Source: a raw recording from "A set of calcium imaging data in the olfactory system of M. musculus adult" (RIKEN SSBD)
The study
The authors use in vivo two-photon GCaMP imaging in adult mice to record from olfactory sensory neurons (cell bodies and axon terminals) and mitral/tufted cells, comparing activity during nasal airflow and during odors.

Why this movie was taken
It is one of many trials in an airflow-rate series (50, 100, 200 and 300 are among the rates, probably mL/min). This is rate 50, field anterior3, trial 1, in the olfactory bulb. GCaMP (variant not recorded) reports calcium in sensory neuron axon terminals in glomeruli. Both panels show the same 509 x 509 µm field, 1.99 µm per pixel. Left: fluorescence in gray, fixed contrast, lightly smoothed. Right: dF/F against the mean of 0-9 s; black no change, red to yellow to white increase (+12, +32, +60% or more), blue to cyan decrease (-10, -20%). 104 frames, 0.429 s apart, 0.0-44.2 s, 3-frame running mean. Airflow times are not recorded; onset near 13 s is only inferred from other trials in the series, and the end is unknown. There is no breathing trace and no motion or bleaching correction. Sniffs cannot be resolved; fast flicker or banding may be aliasing. The trial was not chosen for its content and may be uneventful.

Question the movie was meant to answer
Does calcium in these axon terminals change during nasal airflow at this rate, and if so when and in which glomeruli?

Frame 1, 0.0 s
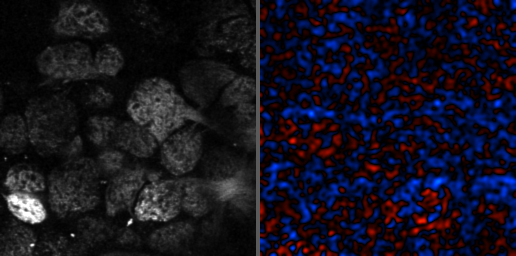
Each rounded compartment here is a glomerulus, where axons of olfactory sensory neurons expressing the same odorant receptor converge from the nasal epithelium. Their terminals contact dendrites of mitral, tufted and periglomerular cells. The terminals carry GCaMP, so the dark pores inside glomeruli are probably unlabelled dendrites and other processes, while the tapering strands leading into some glomeruli are incoming axon bundles.

Other work shows that odorants open cilia channels through cAMP, and that many of these neurons also respond to the mechanical force of airflow. Spikes then open presynaptic calcium channels, driving glutamate release, which periglomerular GABA and dopamine can restrain. The trial asks whether airflow at rate 50 engages this pathway, and in which receptor-defined glomeruli.

For now the terminals appear to be at baseline. Small increases and decreases are intermingled, and no glomerulus fills coherently with a calcium rise. Weak bands run across glomerular borders and the spaces between them, which fits scan-related aliasing of breathing or movement better than receptor-specific input. Resting fluorescence differs widely, with one small glomerulus far brighter than its neighbours; that could reflect GCaMP expression, depth or resting calcium, so brightness alone does not identify active inputs.

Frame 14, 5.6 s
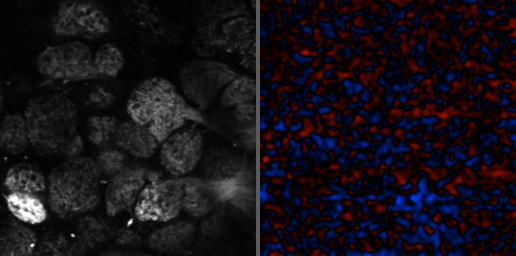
The sensory axon terminals remain at rest: no glomerulus develops a calcium rise that fills its outline and lasts. This suggests that no receptor-defined group of neurons is yet being driven together. Individual olfactory neurons are known to fire spontaneously, but their unsynchronised spikes would largely average out among the thousands of axons converging on each glomerulus.

The coarsely textured glomerulus beside the broad axon bundle fluctuates most, from patchy increases at first to a weak decrease now. At 4.7 s its increases and decreases lie side by side, following its bright axon clumps and dark pores, so slight tissue movement is likelier than calcium entry. The wider field also shifts from slightly below to slightly above baseline in places, crossing glomerular borders, which argues against receptor-specific input. Calcium coupled to single breaths could still be present but unresolved.

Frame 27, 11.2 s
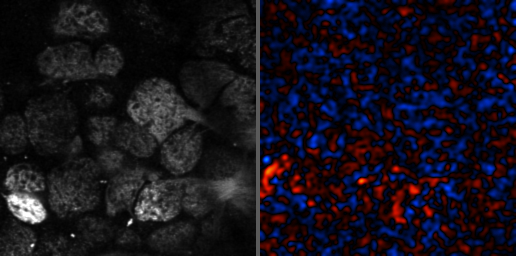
The sensory axon terminals still show no sustained, glomerulus-wide calcium rise, so there is no sign yet of synchronous receptor-specific input. The topmost glomerulus brightens briefly at 9.4 s, roughly within its outline, but is back among the background fluctuations at 10.3 s. A short burst of spontaneous input is possible, but a single transient is weak evidence, especially with weak bands still drifting across several glomeruli.

The strongest change comes at 11.2 s, in the glomerulus touching the very bright one. Its increase forms a crescent along the outer edge, with a small decrease beside it, rather than filling the terminal field. The coarsely textured glomerulus brightens along its edge on the same side, and a compact bright spot between them changes too. Calcium entry would not be expected to favour the same edge of separate inputs, so a small tissue shift, perhaps from breathing or body movement, is likelier. The change also precedes the inferred airflow onset near 13 s, although that timing is uncertain.

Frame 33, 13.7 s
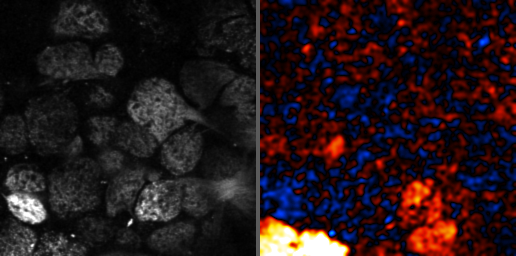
Sensory axons feeding a few glomeruli are now being driven together, giving the first convincing receptor-specific input of the trial. The earlier edge-shaped changes fade by 12.9 s. At 13.3 s, two dim neighbouring glomeruli below the very bright one light up across their visible terminal fields, and by 13.7 s they exceed a 60% rise. The coarsely textured glomerulus and the one below it follow more weakly, as does a small one beside the large dim glomerulus. These rises fill outlines without paired decreases, so synchronous spiking and presynaptic calcium entry explain them better than movement.

The timing fits the inferred airflow onset, and other trials of this field rise at the same moment, although frame averaging blurs the exact start and order. Airflow could act through mechanical force or carried odorants; this trial cannot separate them. Stronger responses may reflect more sensitive receptors or greater exposure in their epithelial zone. The very bright glomerulus goes the other way: its terminals already dip by about 4% at 13.7 s, so high resting fluorescence does not mark the excited inputs, and a decrease begins almost as early as the rises.

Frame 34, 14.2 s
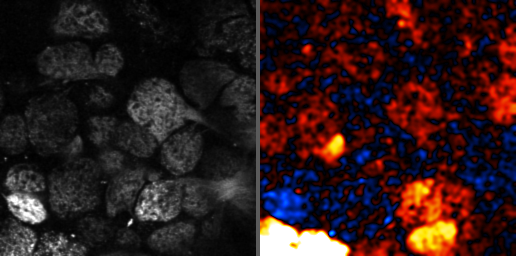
The airflow-related input is strengthening and spreading to more receptor-defined groups of sensory axons. The two glomeruli that led the response now sit above the top of the dF/F range almost throughout, but their fluorescence itself is still brightening. The coarsely textured glomerulus, the one below it and the small one beside the large dim glomerulus all rise further. Weaker increases now fill much of the glomerulus with the tapering bundle, two at the field's far edge and the coarsely textured glomerulus's neighbour. They also appear in a faintly labelled patch near the top, in a small faint glomerulus at the opposite edge and in the large dim glomerulus with its neighbour, while quiet glomeruli lie between them.

Later recruitment could reflect less sensitive receptors reaching threshold or later exposure in the epithelium. Frame averaging and calcium build-up over repeated spikes could also delay weak signals, so the order is uncertain.

The very bright glomerulus's dip deepens to about 7% across much of its terminal field. Reduced spontaneous firing or presynaptic inhibition by periglomerular cells could do this; bleaching or a slight focus shift is less likely when its neighbour stays near rest.

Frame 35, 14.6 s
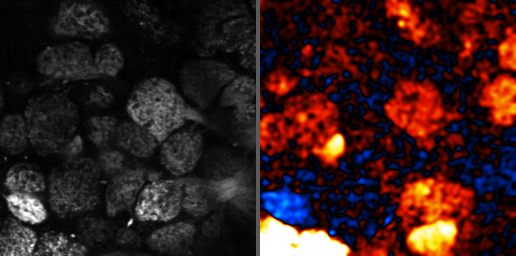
Sensory input reaches its widest extent about now. Terminal calcium peaks in the leading pair, the one below the coarsely textured glomerulus and the small one beside the large dim glomerulus, while later-recruited glomeruli are still climbing. The rise now fills most of the glomerulus with the tapering bundle, both far-edge glomeruli, and the large dim glomerulus with its neighbour. It also fills a faintly labelled patch near the top and a small faint glomerulus at the opposite edge. Others, including the large one beside the very bright glomerulus, stay quiet. The coarsely textured glomerulus changes little, so inputs differ in time course, perhaps through receptor sensitivity or exposure. The tapering bundle rises much less than its glomerulus, as expected if calcium enters mainly through presynaptic channels.

The very bright glomerulus's dip deepens to about 11% across its terminal field. Gradual bleaching is a poor explanation for so quick and local a drop, and repeat trials show the same dip at the same moment, which makes a chance focus shift unlikely. Reduced sensory firing or presynaptic inhibition fits better.

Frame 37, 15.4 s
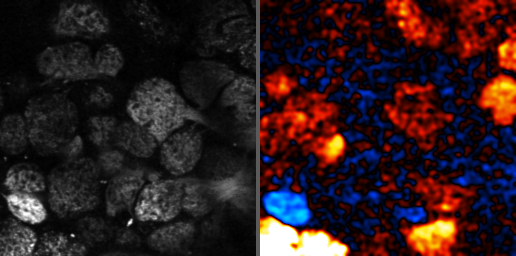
The airflow-related input has passed its peak and is splitting into faster and slower responses. Calcium is falling in the terminals of the coarsely textured glomerulus and, more gradually, in the one with the tapering bundle, so each keeps only a patchy rise by 15.4 s. The two leading glomeruli still exceed the dF/F range, but their fluorescence is already dropping steeply. The small glomerulus beside the large dim one and the one below the coarsely textured glomerulus lose about a quarter to a third of their rise. The far-edge pair, the faint patch near the top and the large dim glomerulus largely hold theirs.

Where input fades, sensory neurons may be adapting, or periglomerular GABA and dopamine may be restraining presynaptic calcium entry. In the coarsely textured glomerulus, a small decrease opens at its lower edge beside a remaining rise. The same corner darkens first in repeat trials, so this is probably the start of a real calcium fall rather than tissue movement.

The very bright glomerulus's dip deepens to about 15% and fills its outline while the glomerulus touching it stays near baseline. This favours reduced input or local presynaptic inhibition over a broad focus shift, without proving either.

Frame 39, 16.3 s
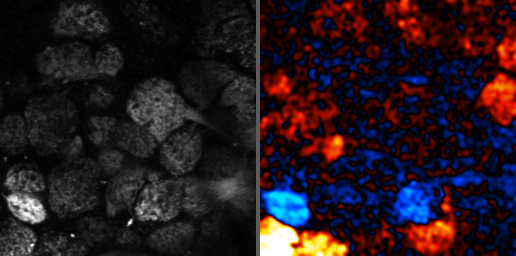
The sensory axon input is now declining across the responsive glomeruli, and in the coarsely textured one it has turned into a drop below rest. Its terminals fall from a patchy rise to a decrease of about 10% that fills much of the outline by 16.3 s. Clearance of calcium should only return terminals to rest, so an undershoot suggests less spontaneous firing after the burst or presynaptic inhibition by periglomerular cells. Faint dimming toward the broad axon bundle leaves a small focus contribution possible.

The glomerulus with the tapering bundle is almost back at baseline. The far-edge pair, the large dim glomerulus and the small one beside it, the faint ones near the top and opposite edge, and the one below the coarsely textured glomerulus weaken but stay raised. One leading glomerulus has dropped partly back into range after losing most of its peak signal; its partner, declining more slowly, remains mostly above it. Sensory adaptation could explain a decline in all of them at once, as could airflow that weakens after its onset. The very bright glomerulus stays suppressed.

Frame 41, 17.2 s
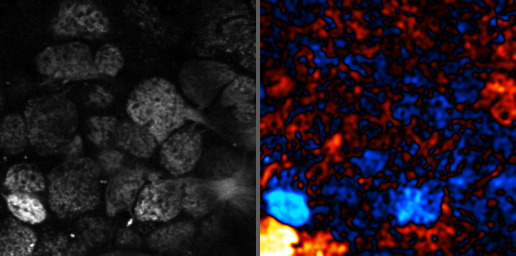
Calcium is still falling in the sensory axon terminals that responded to airflow, while suppression is becoming more extensive. The glomerulus below the coarsely textured one fades to a weak, patchy rise, and the far-edge pair and the small one beside the large dim glomerulus also shrink toward baseline. One leading glomerulus weakens further; its partner, still mostly above range, begins to fall at its margins.

The decrease in the coarsely textured glomerulus spreads across nearly its whole outline, supporting a real calcium fall, although a thin rise persists along one edge, where movement may contribute. A small dim glomerulus nearby now dips weakly too.

The two main dips may have different causes. The coarsely textured glomerulus was excited first, so feedback from its own periglomerular cells is plausible. The very bright one showed no rise beforehand. In other work GABA-B inhibition of these terminals acts largely within a glomerulus (PMC7335155), so inhibition from neighbours is a weaker explanation here than reduced firing of its own sensory neurons, which in other work are often spontaneously active (PMC13116878).

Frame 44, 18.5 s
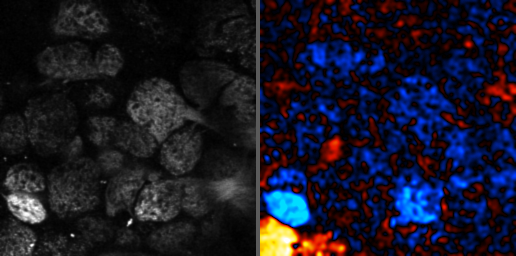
Sensory axon terminals across much of the field now fall slightly below rest as the airflow-evoked input continues to fade. By 18.5 s weak decreases of roughly 3–6% occupy the elongated glomerulus near the top, the one with the tapering bundle and the one touching the very bright glomerulus; the round one below the bundle dips only faintly and in part. Because only the bundle glomerulus had clearly been excited, feedback from its own earlier response cannot explain them all. Inhibition spreading between glomeruli or reduced sensory firing is possible, but such shallow, widespread dimming could also reflect a slight focus shift. The two deep dips persist and stand well apart from it.

The far-edge pair keeps shrinking, and the glomerulus below the coarsely textured one is nearly at baseline. The stronger leading glomerulus drops further into range, while its partner has settled at a much lower, patchy rise and the small one beside the large dim glomerulus remains raised, so some input probably continues. The small dim mid-field glomerulus keeps the shallow dip that began near 17 s.

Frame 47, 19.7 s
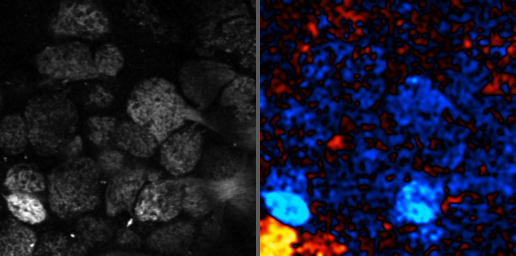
Sensory input continues to fade while terminal calcium falls further in glomeruli that had responded. The coarsely textured glomerulus dips more deeply across most of its outline, and the one with the tapering bundle now holds a weak but more coherent decrease. The glomerulus below the coarsely textured one begins to slip below rest in patches. All three were excited earlier, so reduced firing after the burst or lasting feedback inhibition is plausible. The very bright glomerulus stays near 20% below rest without an earlier rise, and the one touching it drifts to about 7% below, so that sequence cannot explain every dip.

The far-edge pair has returned nearly to baseline, and the small glomerulus beside the large dim one shrinks to a compact rise, probably as their remaining input wanes. One leading glomerulus stays well raised and its partner holds a low plateau, so some sensory drive probably persists.

The elongated glomerulus's decrease noted at 18.5 s has broken into patches, making sustained suppression there less convincing. Weak dimming also crosses the broad axon bundle region, so a focus shift may contribute to the shallow dips.

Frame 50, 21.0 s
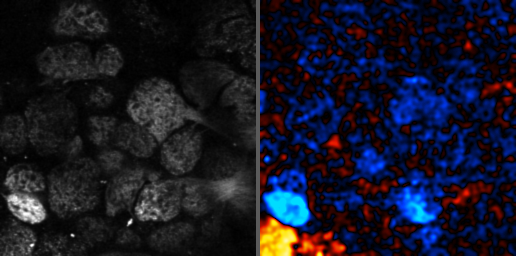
Suppression appears to ease in part of the coarsely textured glomerulus, while the other dips and the leading responses largely hold. Calcium in its sensory axon terminals moves back toward rest in the upper half, but the lower edge stays well below baseline. Lifting presynaptic inhibition or returning spontaneous firing could explain this, though all these terminals should carry the same receptor's input, so such an uneven recovery is suspicious. A weak rise also broadens from the border of its neighbour toward the broad axon bundle without filling a glomerulus. This pairing suggests that a slight tissue or focus shift now shapes part of the pattern.

The very bright glomerulus remains suppressed throughout its outline, and the one with the tapering bundle stays weakly below rest. The small dim mid-field glomerulus deepens the shallow dip it has held since about 17 s, now near 7%, which makes a real fall in its sensory input more plausible than a passing fluctuation. The leading pair has stopped falling, one well raised and the other on a low plateau, consistent with continuing sensory drive.

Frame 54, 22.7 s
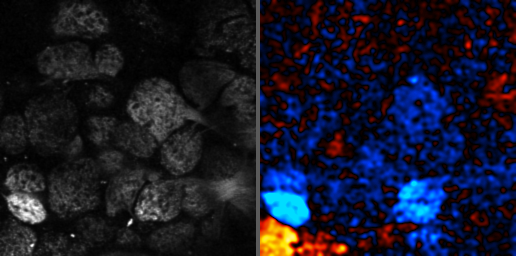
Suppression again spans the coarsely textured glomerulus, so the easing seen at 21.0 s was probably not a real lifting of inhibition. Calcium in its terminals falls across most of the outline by 21.9 s and stays low, while the weak rise toward the broad axon bundle fades. That opposite, joint change fits a slight tissue or focus shift superimposed on a lasting calcium fall, from reduced firing or presynaptic inhibition.

The glomerulus touching the very bright one now dips more evenly, to about 9%, the one below the coarsely textured glomerulus to about 5%, and the one with the tapering bundle stays weakly below rest across much of its outline. Shallow dimming between glomeruli still allows some focus contribution. The compact mid-field dip persists, though the dimming around it makes its border less distinct.

Beyond the tapering bundle, a patchy rise of a few percent grows in the glomerulus at the field edge, perhaps from renewed sensory input, though movement could contribute. The leading pair and the small glomerulus beside the large dim one remain raised.

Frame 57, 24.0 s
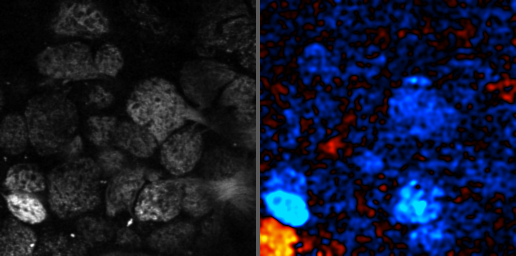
The low plateau of input in the weaker leading glomerulus is ending: its terminal calcium drops to a patchy rise near baseline by 24.0 s. In other trials of this field, at this and higher rates, sustained responses also fall most steeply near 24 s, so airflow probably stopped shortly before this, which explains the drop better than adaptation alone. Its stronger partner declines more slowly, perhaps because its sensory neurons keep firing or clear calcium slowly, and the small glomerulus beside the large dim one keeps a trace. The far-edge patch shrinks, giving no support to the renewed input suggested at 22.7 s.

Suppression is near its greatest extent. The dip in the glomerulus with the tapering bundle becomes more even across its terminals, and the glomeruli touching the very bright one, below the coarsely textured one and in mid-field all lie about 8–9% below rest. Part of the elongated glomerulus dips too, but only briefly so far, and a slight focus shift could contribute to these shallow changes.

The very bright glomerulus stays about 20% below rest. The coarsely textured one remains low but becomes more uneven, so movement probably still shapes its pattern.

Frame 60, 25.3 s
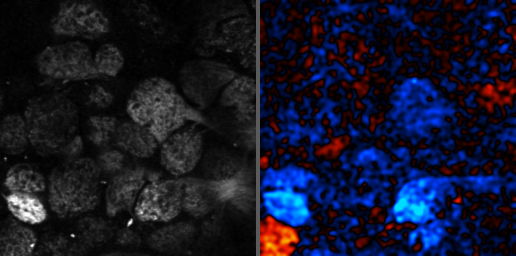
Suppression of the very bright glomerulus is starting to lift. From about 24.5 s its terminal calcium climbs steadily from roughly 20% to 13% below rest, in the core as much as at the margin. A small tissue shift would change mainly the edges, and the same recovery begins about now in other trials of the field. It follows the fall of the sustained excitatory responses closely, so this glomerulus was probably held down for as long as air flowed, and its sensory neurons are now resuming spontaneous firing or being released from inhibition.

The coarsely textured glomerulus does not recover with it: its dip stays near 14% and extends along its upper outer edge, and a thin decrease follows the margin of the broad axon bundle. Receptor-specific inhibition would not follow a bundle's border, so a small tissue shift probably adds to that outline, but the dip itself persists.

The stronger leading glomerulus eases but stays raised, while its partner reaches baseline. The small glomerulus beside the large dim one keeps a weak rise. The decrease in the glomerulus with the tapering bundle weakens a little, and the elongated glomerulus's brief dip is gone, which argues against bleaching there. The far-edge patch broadens again, so renewed input is possible, though movement could produce it too.

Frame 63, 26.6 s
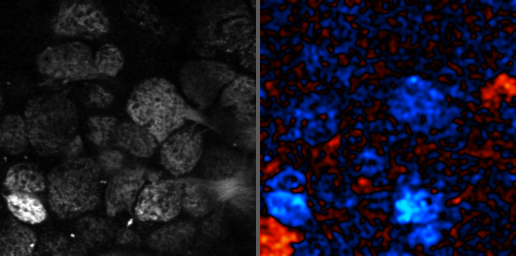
Release from suppression continues in some sensory axon populations while one at the far edge brightens. The very bright glomerulus has recovered to about 11% below rest, and the glomerulus touching it to about 5%, consistent with spontaneous firing returning after the airflow.

In the far-edge glomerulus beyond the tapering bundle, terminal calcium climbs from 25.7 s, and the patchy rise becomes compact and stronger by 26.6 s. The movement-like dimming along the broad axon bundle fades meanwhile, so a shared tissue shift explains this growth less well, though the field edge cuts off part of the glomerulus. Only the part farther from the coarsely textured glomerulus brightens, whereas the early response filled the outline, so this may be a separate input or a lingering one. Similar trials of this field keep the same spot raised late on, which favours persistent calcium over a chance late breath.

The small glomerulus beside the large dim one shrinks to a thin remnant, while the stronger leading glomerulus stays raised.

The coarsely textured glomerulus loses its outer-edge dip along with the bundle's, but its core stays deeply low, which separates a movement component from a lasting calcium fall. The tapering-bundle glomerulus and the compact mid-field one also remain below rest.

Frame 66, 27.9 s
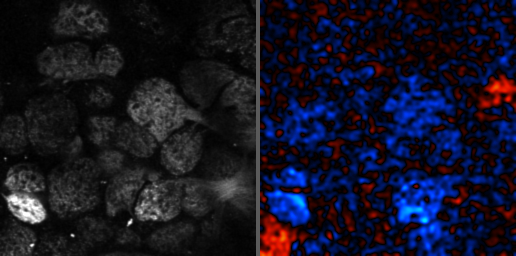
The airflow response is now reduced to little more than two raised sensory axon populations, and suppression is lifting. The last remnant in the small glomerulus beside the large dim one dissolves into background by 27.9 s, so that input has probably ended. The stronger leading glomerulus eases again but stays raised. The far-edge glomerulus strengthens to about 10% by 27.5 s, which favours persisting calcium over a single brief burst.

The very bright glomerulus has regained more than half of its lost signal, with its terminals now about 7% below rest, so its sensory neurons are probably returning to their spontaneous rate. The coarsely textured glomerulus recovers only partly: the deepest part of its dip shrinks toward its lower edge, and the rest becomes shallower and pitted. Faint dimming beside the broad axon bundle returns at the same time, so movement contributes, but the overall easing is probably real because repeat trials show it too.

The tapering-bundle glomerulus's decrease grows paler and blends with weak dimming in the round one below, which looks less receptor-specific. The mid-field dip has lost its compact outline, leaving only a slight decrease.

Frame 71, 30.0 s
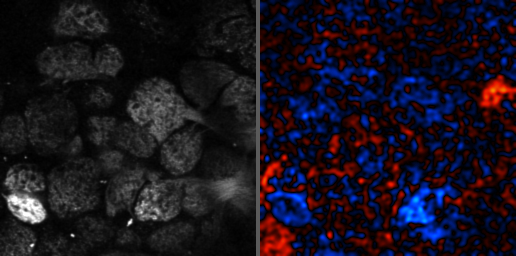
Recovery from suppression is nearly complete in several sensory axon populations, while the two remaining excited ones diverge. Terminal calcium in the very bright glomerulus is only about 4% below rest by 30.0 s, leaving a faint ring. The shallow decrease in the tapering-bundle glomerulus thins to patches, and the one in the glomerulus touching the very bright one largely clears, as does that below the coarsely textured glomerulus. Returning spontaneous firing or lifting presynaptic inhibition could explain this. A crescent-shaped rise along the touching glomerulus's outer edge, much as at 11.2 s, shows that a tissue shift is present too, and such a shift would also leave a ring on so bright a glomerulus.

The far-edge glomerulus weakens around 29 s, then brightens again into a compact rise, suggesting fluctuating rather than steady sensory drive, though movement at the field edge remains possible. The stronger leading glomerulus eases further, consistent with waning input.

The coarsely textured glomerulus stays about 6% low. Its dip spreads along with dimming beside the broad axon bundle, then retracts as that dimming fades, again separating movement from a persistent calcium fall.

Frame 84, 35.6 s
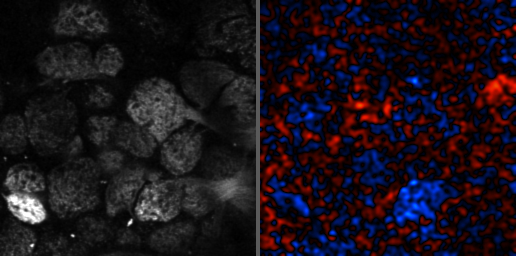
The last of the leading airflow inputs is ending. Calcium in the stronger leading glomerulus falls from a rise that still fills its terminals at 30.9 s to weak patches near baseline by 33.9 s, about 20 s after it began. If airflow stopped near 24 s, as the fall of other sustained responses suggests, this tail reflects lingering firing or slow calcium clearance in that receptor's axons. The far-edge glomerulus peaks around 30.9 s and eases but stays raised, so its late signal has a separate time course.

Suppression still covers much of the coarsely textured glomerulus, at about 6–10% below rest, and it holds while the surrounding tissue drifts from slightly below baseline to slightly above by 35.6 s. That makes general bleaching or a uniform shift a poor explanation, and favours reduced firing or lasting presynaptic inhibition.

The very bright glomerulus completes its recovery, from about 3–4% below rest at 31–34 s to within about 1% at 35.6 s. The band left along one edge looks like a slight displacement of a bright outline rather than suppression. The tapering-bundle glomerulus is largely back at rest. A mid-field rise at 35.6 s fills no single glomerulus, so it is not convincing input.

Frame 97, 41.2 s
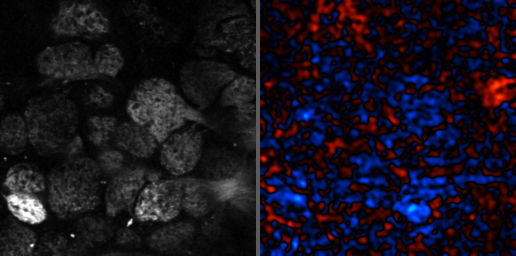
Sensory input to the field has settled into a late state: one population is still excited, one remains weakly suppressed, and the leading airflow responses do not return. Axon terminals in the far-edge glomerulus stay raised by roughly 6–8%, weakening slightly near 37.3 s and then recovering, so their drive or retained calcium probably continues, although the field edge hides part of the glomerulus.

The coarsely textured glomerulus stays about 4–7% below rest, about 25 s after its dip began. Feedback from the initial burst alone could hardly last this long after the excitation ended, so reduced sensory firing or continuing inhibition fits better; in other work presynaptic inhibition of these terminals has a tonic as well as a feedback component (PMC5767172). By 41.2 s the dip is deepest in a lower patch, but thin bands crossing several structures suggest aliasing.

The very bright glomerulus is within about 2% of rest as a whole. Its remaining pattern shifts between a band and patches while the crescent on its neighbour comes and goes, as expected from small movements rather than renewed suppression. A very shallow dip recurs in the tapering-bundle glomerulus near 37 and 41 s, barely beyond background.

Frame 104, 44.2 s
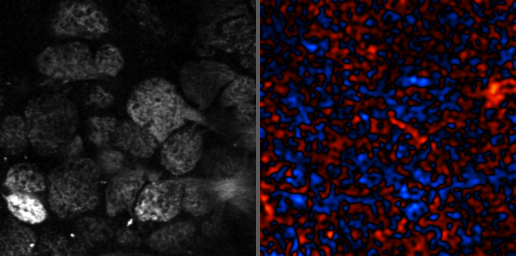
Slight tissue movement now shapes most of what changes at the end of the trial, while one population of sensory axons probably still holds raised calcium. Around 42.9 s several glomeruli brighten along the same outer or lower edges. The crescent returns beside the very bright glomerulus, and a thin rise traces the lower border of the tapering-bundle glomerulus as its top edge dims. Separate receptor inputs would not share such a geometry, and a displacement well under a micrometre is enough to produce it. The coarsely textured glomerulus's dip breaks into patches at the same moment and averages only a few percent, so returning spontaneous firing or easing inhibition cannot be separated from displacement. The very bright glomerulus is back at rest apart from a narrow edge.

The far-edge glomerulus weakens near 42.9 s and strengthens again by 44.2 s, consistent with fluctuating drive, though the field edge leaves movement possible.

Overall, this trial shows a selective calcium rise near 13 s in several glomeruli with staggered decay, and a dip in the very bright glomerulus that began with it and began to lift at about 24.5 s. Its link to airflow and its trigger, mechanical or chemical, remain inferred.

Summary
Olfactory sensory axons expressing the same receptor converge on glomeruli, where spikes open presynaptic calcium channels and drive glutamate release. GCaMP reports that calcium here. Until about 13 s the terminals stayed near rest, with mainly movement-like or aliased fluctuations. From 13.3 s two dim neighbouring glomeruli rose together, passing 60% by 13.7 s and peaking at 14.6 s. Others joined more weakly by 14.6 s, including the coarsely textured and tapering-bundle glomeruli, a far-edge pair, the large dim glomerulus and its neighbours, and a faint patch near the top, while several stayed quiet.

Most responses then fell quickly. The coarsely textured glomerulus dropped below rest by 16.3 s and recovered only partly from about 27 s, staying weakly low until about 41 s. The tapering-bundle glomerulus, the one below the coarsely textured one and the one touching the very bright one dipped more shallowly and were nearly back by 30 s. The leading pair kept a lower plateau; the weaker fell to baseline at about 24–25 s, the stronger only near 34 s. The very bright glomerulus dipped from 13.7 s without an earlier rise, held about 20% below rest until 24 s, and recovered almost fully by 30–35 s. Part of one far-edge glomerulus rose again from 25.7 s and stayed raised, unevenly, to the end.

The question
Yes, terminal calcium changed at this rate, in selected glomeruli and in both directions. Frames at 13.3–14.6 s show outline-filling rises in the leading pair, the coarsely textured glomerulus, its neighbour and the one below it, the tapering-bundle glomerulus, the large dim glomerulus and its neighbours, and the far-edge pair. Frames at 13.7–24 s show the very bright glomerulus falling, and from 16.3 s the coarsely textured one.

Airflow times are unrecorded, so the link rests on timing. It is strengthened by other trials of this field. Two repeats at rate 50 show nearly the same rises and dips, and at rates 100–300 responses are prolonged. In every trial sustained signals fall near 24 s, so airflow probably lasted from about 13 to about 24 s. None of this separates mechanical force from odorants. The shallow, widespread dips and the late far-edge rise are less certain.

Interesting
1. The very bright glomerulus fell as its neighbours rose and began to recover when the sustained responses ended. The dip reached about 20% here, 27% at rate 100, 34% at 200 and 42% at 300, so it appears to grow with airflow. The decrease is nearly certain; its cause is not. Its sensory neurons may fire spontaneously and be silenced during airflow. Inhibition from neighbouring glomeruli is less likely, because GABA-B inhibition of these terminals is largely intraglomerular in other work (PMC7335155). Recordings of the cell bodies in the epithelium and local GABA-B/D2 blockade would test this.

2. The coarsely textured glomerulus switched from a rise to a decrease lasting about 25 s. Both repeats show it, but at rates 200 and 300 the same glomerulus stays raised until airflow probably ends. Reduced firing after the burst or continuing inhibition could explain this. I am fairly sure of the decrease, less so of its late size, because small movements reshaped it. Varying airflow duration with receptor blockade and a calcium-insensitive reference fluorophore would help.

3. At this rate most inputs peaked within about 2 s and then collapsed although airflow probably continued, whereas at rates 200 and 300 most were sustained. Adaptation, or a force too weak to keep neurons firing, could explain this. The time courses are certain; sizes in dim glomeruli are not, because the undeducted detector offset understates their dF/F. Timed steps of filtered air with breathing recorded, plus odorant-channel (Cnga2) knockouts, could separate these explanations.

